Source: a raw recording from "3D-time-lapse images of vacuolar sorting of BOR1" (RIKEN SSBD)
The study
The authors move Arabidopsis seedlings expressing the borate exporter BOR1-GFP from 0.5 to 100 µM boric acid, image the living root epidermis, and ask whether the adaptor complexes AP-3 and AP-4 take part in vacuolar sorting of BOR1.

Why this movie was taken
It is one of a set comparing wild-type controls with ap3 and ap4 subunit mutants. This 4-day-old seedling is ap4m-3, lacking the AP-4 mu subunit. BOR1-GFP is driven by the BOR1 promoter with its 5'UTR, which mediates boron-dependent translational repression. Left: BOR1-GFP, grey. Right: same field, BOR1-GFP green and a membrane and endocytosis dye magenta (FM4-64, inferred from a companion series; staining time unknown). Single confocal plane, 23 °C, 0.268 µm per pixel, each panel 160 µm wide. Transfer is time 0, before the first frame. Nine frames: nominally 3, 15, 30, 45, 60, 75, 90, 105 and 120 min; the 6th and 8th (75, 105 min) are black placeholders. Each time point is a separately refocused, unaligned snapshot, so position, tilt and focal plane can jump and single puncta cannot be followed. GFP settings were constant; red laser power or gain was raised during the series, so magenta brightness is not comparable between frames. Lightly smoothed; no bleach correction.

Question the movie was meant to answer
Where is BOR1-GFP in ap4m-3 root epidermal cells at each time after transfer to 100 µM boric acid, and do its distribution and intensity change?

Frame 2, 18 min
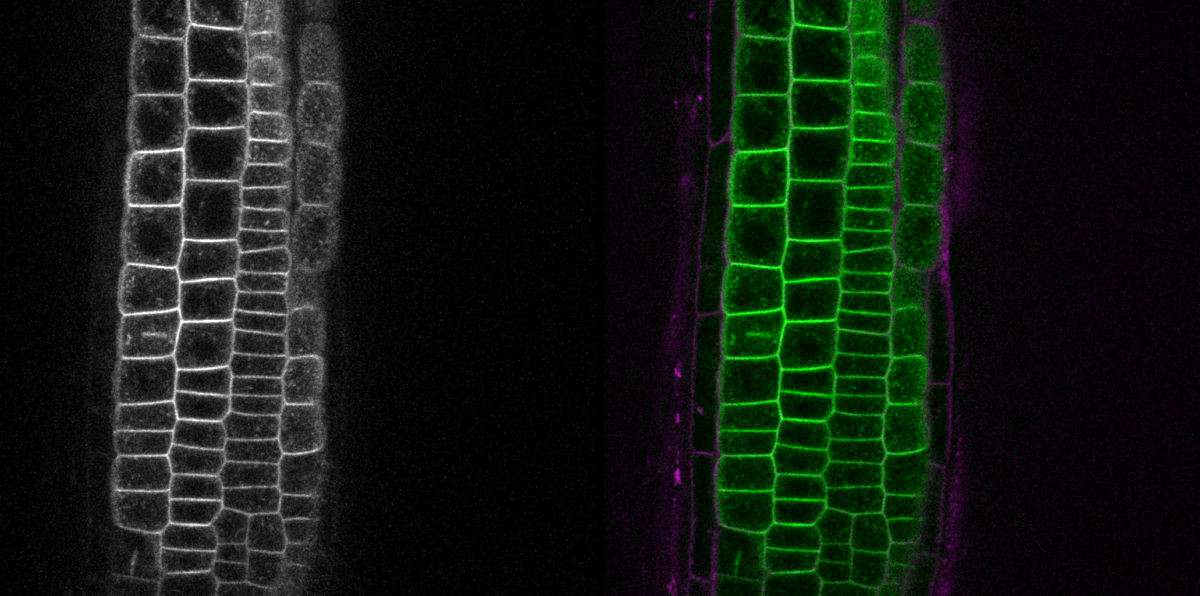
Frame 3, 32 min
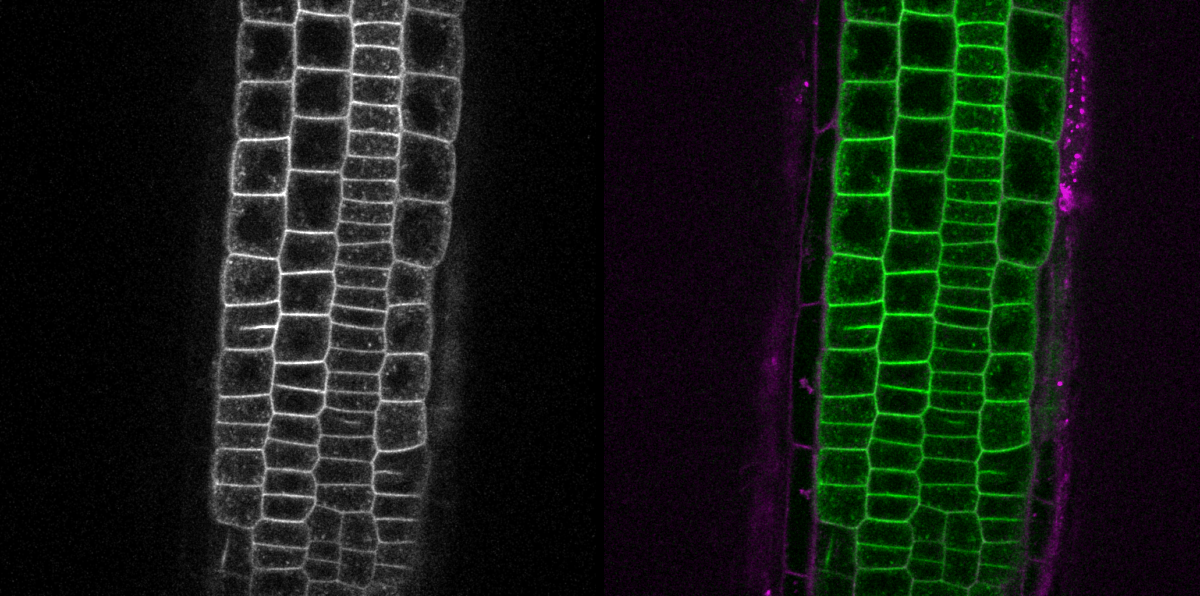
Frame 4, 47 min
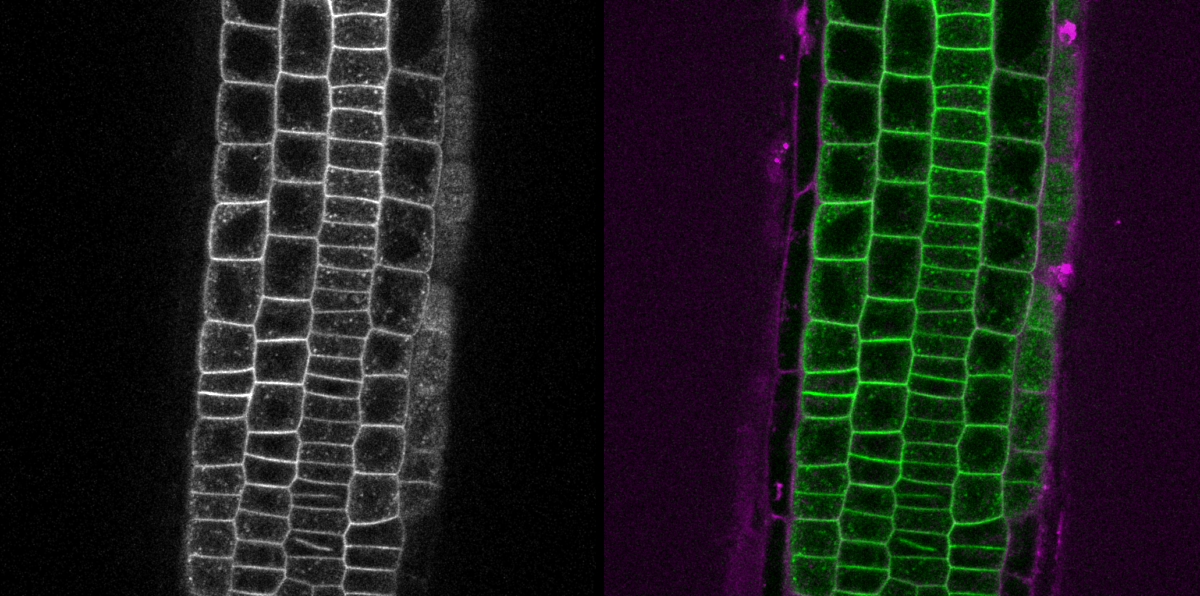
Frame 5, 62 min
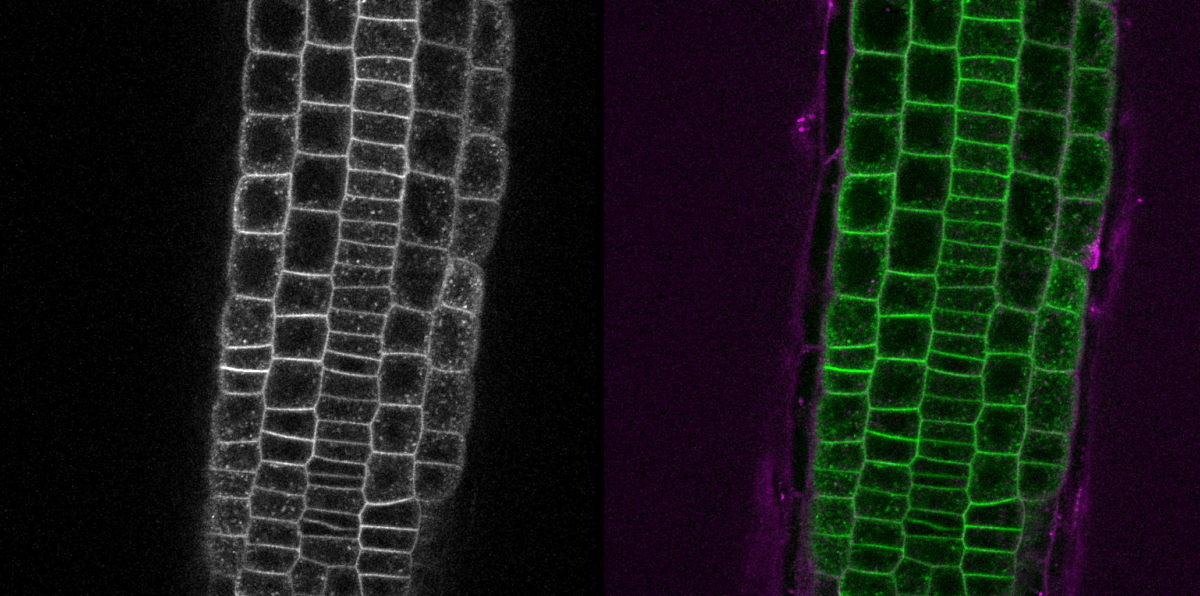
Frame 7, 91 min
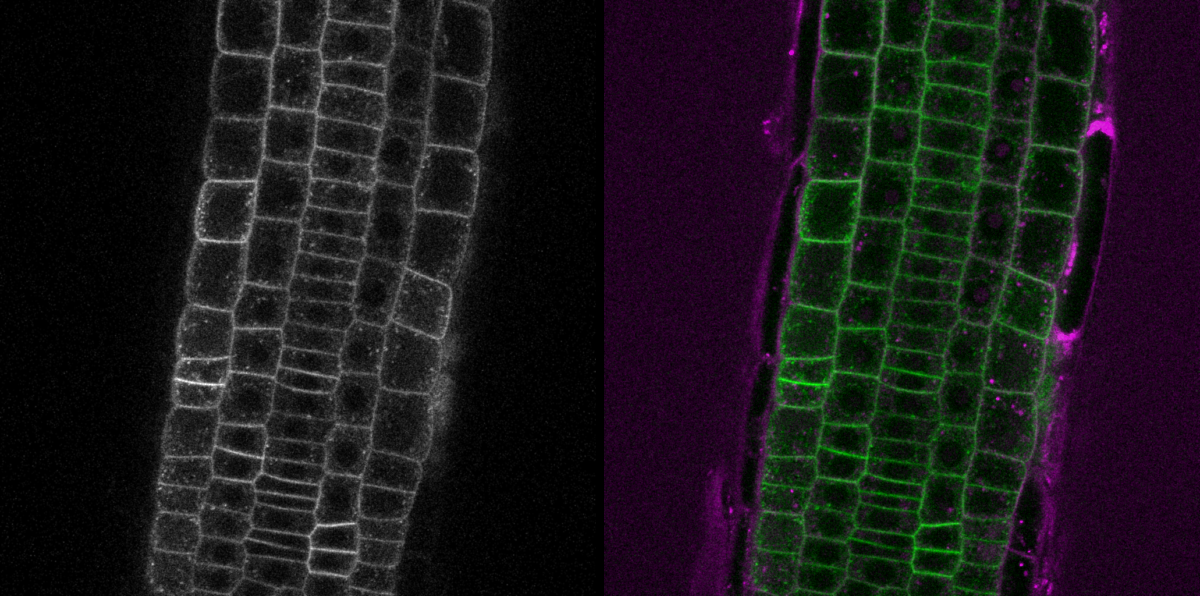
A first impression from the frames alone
Young division walls gain or keep BOR1 while older walls of the same cells and neighbours lose it. The left-file wall brightens until 62 min, then falls by about half by 120 min but still stands out. In the narrow file the two new plates are brighter than the older walls beside them at 120 min, and the first is brighter than at 62 min, although outlines in general have fallen to a third. Known: cytokinetic membrane receives heavy secretory and recycled traffic. Inference: BOR1 removed from old membrane, or still being synthesized, may be redirected to new membrane, or young membrane may lack the uptake machinery or the ubiquitination that clears BOR1. If new delivery contributes, BOR1 synthesis or recycling continues late into high boron.

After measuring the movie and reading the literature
Dividing root cells may clear BOR1 later
After boron is raised, five of six dividing Arabidopsis root cells in three adaptor-mutant seedlings had almost no internal dots of the boron exporter BOR1, and the same five kept more of it on their old end walls on average than non-dividing neighbours, clearly so in only two.

The tests that would settle this are missing: no division was caught in the two wild-type movies, nothing here measures endocytic flux, and the retention comparison was not blinded or permuted.

After boron is raised, root cells pull the exporter BOR1 off their plasma membrane and destroy it. The first reader saw fresh division walls staying bright while older walls fade. In this ap4m-3 root that is there. The left-file plate rises from 59 at 3 min to 227 at 62 min and ends at 112, against 54-67 on the old walls of its pair. One narrow-file plate is brighter at 120 than at 62 min (82 vs 58), and both exceed the old walls beside them. It is not general: the second narrow-file plate fades from 47 min, and in ap3m-1 the new plate stays dimmer than the old walls.

What is more consistent is the state of the dividing cell. In five of six divisions, across ap4m-3, ap4b-2 and ap3m-1, BOR1 spots are nearly absent from plate formation to 62 min: 3 in 11,726 pixels against 222 in 48,968 in neighbours at matched distance from walls. The same five keep more BOR1 on their old end walls on average, but both walls lie outside the control range in only two (0.86-1.00 left, against 0.38-0.46; two controls each). The other three overlap controls, the sixth, the first reader's main example, shows no retention, and ap4b-2 loses its difference by 120 min. Later or in whole interiors, some dividing cells have as many or more spots than neighbours.

Delivery to the plate is expected from known rerouting of plasma-membrane proteins in cytokinesis (PMC3979144). Slower internalization over the whole cell would add an account of few spots and retained old walls, but this is inference; fast transfer from endosome to plate, synthesis, or plain cell-to-cell variation remain possible.

Could the recording produce it? These are single-plane, refocused, smoothed snapshots, so depth could alter walls and spots. Gamma was undone, and controls are parallel walls of the same file and plane, so display scaling, bleaching and drift of the whole field should not separate dividing cells from neighbours. Without Z-stacks, local focus and nuclei filling small daughters are not excluded. The dye comparison is mixed.

The source paper was not found; its record is silent on division. Nothing retrieved reports delayed BOR1 clearance in dividing cells, but searches ran out. The mitotic shutdown of endocytosis in animal cells is the nearest idea (abstract only).

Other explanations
1) Young membrane alone is resistant (first reader): fits D1 and perhaps D2, D4; fails for D6, whose plate is dimmer than retained old walls; 20%. 2) Endocytosed or new BOR1 is quickly sent to the plate (known rerouting, PMC3979144): could empty endosomes and fill the plate, likely as a contributor; alone it predicts draining of old walls, not seen in D3 or D6; 20%. 3) Cell-to-cell variation in BOR1 clearance unrelated to division: not excluded for old walls with six cells; 10%. 4) Geometry, focus or nuclei filling small daughters: controls are parallel walls in the same file and plane, and spots were counted in bands at matched distance from walls, but no Z-stack exists; 5%. Red dye is lower at ap4m-3 plates than at most old walls but higher at the ap4b-2 plate (38 vs 23 at 120 min), and may reach plates late, so it does not settle this. 5) Continued synthesis: untested, could contribute to any.

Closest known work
Nearest opened: PMC3979144 (passages): in Arabidopsis cytokinesis secreted and endocytosed PIN1 and PEN1 go to the division plane. Same: delivery of plasma-membrane proteins to the plate. Left as new: delayed boron-triggered clearance in the dividing cell, with few BOR1 spots. PMC3954168 (passages): in BY-2, BOR1-GFP is about 5 times denser at faces between daughter cells than at exposed faces; no division time course in the passages read. PMC1087477 (passages): endocytic vesicles at the preprophase band; earlier stage. PMC5698777 (passages): blocking DRP1A blocks BOR1 endocytosis. PMC8136889, PMC4737877 (searched inside): no match for cell plate, dividing or cytokinesis. PMC3924242 (not opened, abstract): mitotic shutdown of clathrin endocytosis in mammalian cells.

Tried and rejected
The frame-wide ridge median as denominator ('nb') included dim non-wall pixels and was dropped. D1 retention starts at frame 2 because frame 1 is near saturation. The first spot count used interiors of unequal size; a check repeats it in bands at matched distance from the walls, at three thresholds. Needed but not possible: a wild-type division (no forming plate found), Z-stacks, cycloheximide or photoconversion, a non-degraded BOR1, flux tracking. Not run because the call limit was reached: a blinded search for all divisions and a permutation test of wall retention. Dividing cells were chosen by eye from visible plates. The search on mitotic endocytosis in plants was refused, so novelty is incompletely checked.

